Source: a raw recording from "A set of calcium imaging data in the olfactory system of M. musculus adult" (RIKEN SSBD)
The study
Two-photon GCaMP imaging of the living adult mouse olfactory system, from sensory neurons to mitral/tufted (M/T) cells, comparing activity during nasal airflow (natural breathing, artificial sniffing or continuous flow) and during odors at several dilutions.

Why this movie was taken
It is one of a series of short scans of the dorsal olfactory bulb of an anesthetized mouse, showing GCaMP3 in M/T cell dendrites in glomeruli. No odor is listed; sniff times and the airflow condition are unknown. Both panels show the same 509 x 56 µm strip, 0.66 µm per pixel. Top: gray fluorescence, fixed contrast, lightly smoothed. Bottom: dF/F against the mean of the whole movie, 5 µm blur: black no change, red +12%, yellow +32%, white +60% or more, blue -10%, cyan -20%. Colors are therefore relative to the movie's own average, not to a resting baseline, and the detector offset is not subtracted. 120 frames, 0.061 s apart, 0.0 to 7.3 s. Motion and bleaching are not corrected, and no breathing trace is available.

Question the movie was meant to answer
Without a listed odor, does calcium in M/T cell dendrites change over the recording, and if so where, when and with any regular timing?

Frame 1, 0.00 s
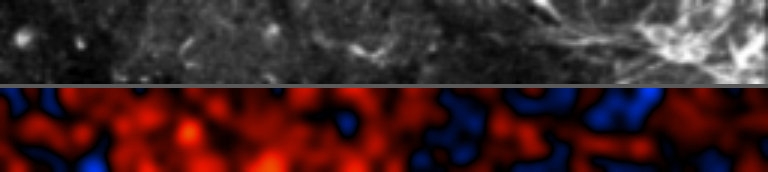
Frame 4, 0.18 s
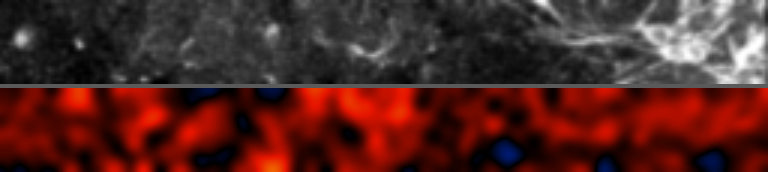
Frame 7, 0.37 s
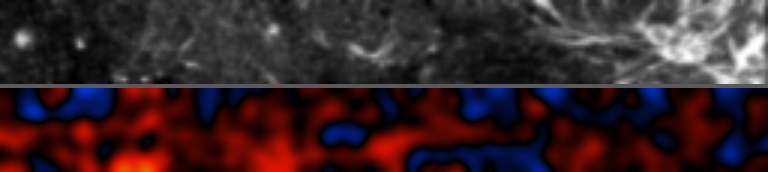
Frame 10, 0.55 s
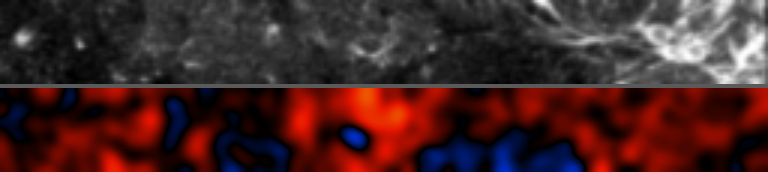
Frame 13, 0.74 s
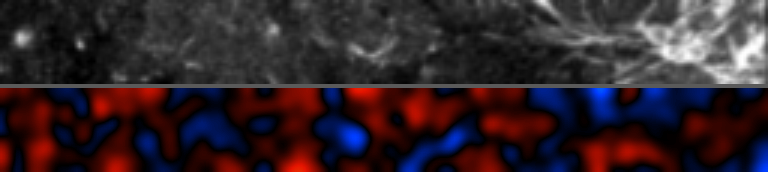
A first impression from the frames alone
Neighbouring areas carry the breath-like ripple at different phases, or not at all. Seen and measured in the notes: the mesh and its converging fibres ripple about every 0.36 s throughout, the curved fibre's tuft lags by about 0.06 s, and the far neuropil shows no locked ripple. Known: sensory neurons and M/T cells can lock to breathing without odor. Inference: different glomeruli may receive airflow input of different strength or timing, or the mesh and tuft may contain different M/T classes. Sideways movement is too small, but uneven axial movement could still differ between regions and produce phase offsets.

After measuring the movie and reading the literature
Neighboring smell-processing areas ripple at different times
In an anesthetized mouse with no listed odor, one area of the smell-processing brain brightens and dims about 2.8 times a second, a neighboring area does so about 60-80 thousandths of a second later and another almost not at all; this resembles the known area-specific response to breathing, but small breathing movements could explain part of the delay.

What would settle the cause, removing nasal airflow, a breathing trace or a reference dye, is not in these files. What follows is what the pixels show.

With no odor listed, the fibre and mesh region of this M/T strip ripples at 2.83 Hz for the whole 7.3 s, 18 cycles with 2.5% jitter. That is a plausible anesthetized breathing rate, which remains an inference. The first reader's contrast is real: the curved fibre trails by 59 ms and its surrounding neuropil by 79 ms [69-90], stable in both halves, while the neuropil farther left shows no detectable lock. An injected ripple of 1-2% was detected there, so a ripple as large as the tuft's is absent, though up to about 1% could hide. The area farther left still ripples weakly.

Across four movies, 44 of 107 tiles lock, 23 of those 44 with a lag beyond 30 ms, and 31 of 107 show no lock. But 15 of the 23 come from movie 59; movie 79 has one. The phase step is sharp at the one border measured in 48 and gradual in 59, and the mesh itself varies by about 40 ms, so 'each glomerulus has one phase' is too strong.

Rows are apparently scanned one after another: phase falls with row in 12 of 13 regions, with one opposite. Corrected at an inferred rate, the tuft is uniform at 80-86 ms and stays about 60-65 ms behind the mesh. Same-row comparison gives the lag without correction.

Movement is the serious rival. A tiny locked sideways shift is present in all four strips. The strong fibre ripple is in quadrature to it and survives its removal. The lagging tuft in 48 and the lagging area in 46, however, are in antiphase, and removing the shift cuts their ripple to 1.54 of 2.19% and 1.19 of 2.13%. Two points still favor calcium: far neuropil moves at least as much yet barely ripples, and a single-phase movement cannot make a lag of 60-85 degrees by itself. A mixture could.

I hold calcium at about 85% for the fibre ripple, and a mainly neural lag at about 65%. Airflow drive, glomerular borders and mitral-versus-tufted origin are untested.

None of it is new in kind. Odor-free sniff locking at differing phases is in print (PMC7378796), and the probable source paper, which I could not open, is cited for glomerulus-specific sniff-driven oscillation in projection neurons.

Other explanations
Breathing movement mixed with calcium: a locked sideways shift of 0.02-0.11 native px is present in all 4 movies. Leading areas calcium and lagging areas partly focus change would give an apparent lag; the antiphase in 48 and 46 supports it, while 59 (L -131, edge -123 degrees, only 12-20% of the ripple removed) and the still far neuropil speak against it. Envelope correlations with the shift are inconsistent (-0.49 to 0.31). About 25-30% as the main source of the lag; about 10% as the main source of the whole ripple. 
Scan-line timing: produces row ramps in 12 of 13 regions and changes raw lags by up to 45 ms, but not the 79 ms lag between nearly the same rows. Rejected as the cause of that lag. 
Different mitral/tufted mix: known phase difference (PMC7378796); compatible with the neural reading and not separable here. 
Hemodynamics: no test possible; about 5%. 
Noise: rejected for tuft and fibres (p<=0.008, stable halves).

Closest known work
Nearest opened: PMC7378796 (passages). Same: anesthetized mouse, no odor, two-photon; sniff-locked OSN glomeruli and M/T somata with a spread of preferred phase, 67.5% of tufted and 17.8% of mitral cells locked. Differs: GCaMP6f, breathing recorded, somata for M/T; no side-by-side phase map of M/T tufts in the passages read. Left as new: only that local detail. 
PMC12506969 (passages): states the glomerulus-specific sniff-driven oscillation of Iwata 2017; own work is airflow discrimination. 
PMC13116878 (passages): airflow-driven amplitude varies between glomeruli (citing others); own data are basal calcium in awake mice, not phase. 
PMC6597857 (passages): clean-air responses rare (9.5% of superficial tufted cells, 0 of 89 mitral cells) at 0.25 Hz inhalation, sometimes suppressive. 
PMC8007577 (passages): attributes the bulb's respiratory drive mainly to mechanosensitivity.

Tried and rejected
Saturation and duplicates: at most 0.04% saturated pixels, no duplicate frames; amplitude of the brightest right-edge pixels is near the display ceiling and not trusted. Display smoothing, black level and gamma are applied to the only data available: they can change fractional amplitude and blur borders, but a fixed per-pixel display mapping cannot create a time lag. Scan-line sampling can, and was corrected at an inferred rate. No projection was involved; averaging over rows mixes scan times. The 120 frames are the whole recording, only 18 cycles. 
Gain/additive split: fibres mainly multiplicative (5.1%), the right edge, curve and part of the mesh additive with phases up to about 100 degrees apart; mixed, so not evidence for either side. Sharpness: in strong areas it ripples in phase with intensity (4.1% at lag 2 ms in 48), expected from either bright-structure calcium or refocus. My earlier arguments that sharp structures ripple no more than neuropil and that shift removal changes little are therefore not decisive: the fibres' bright pixels ripple at 4.4%, like the rest.

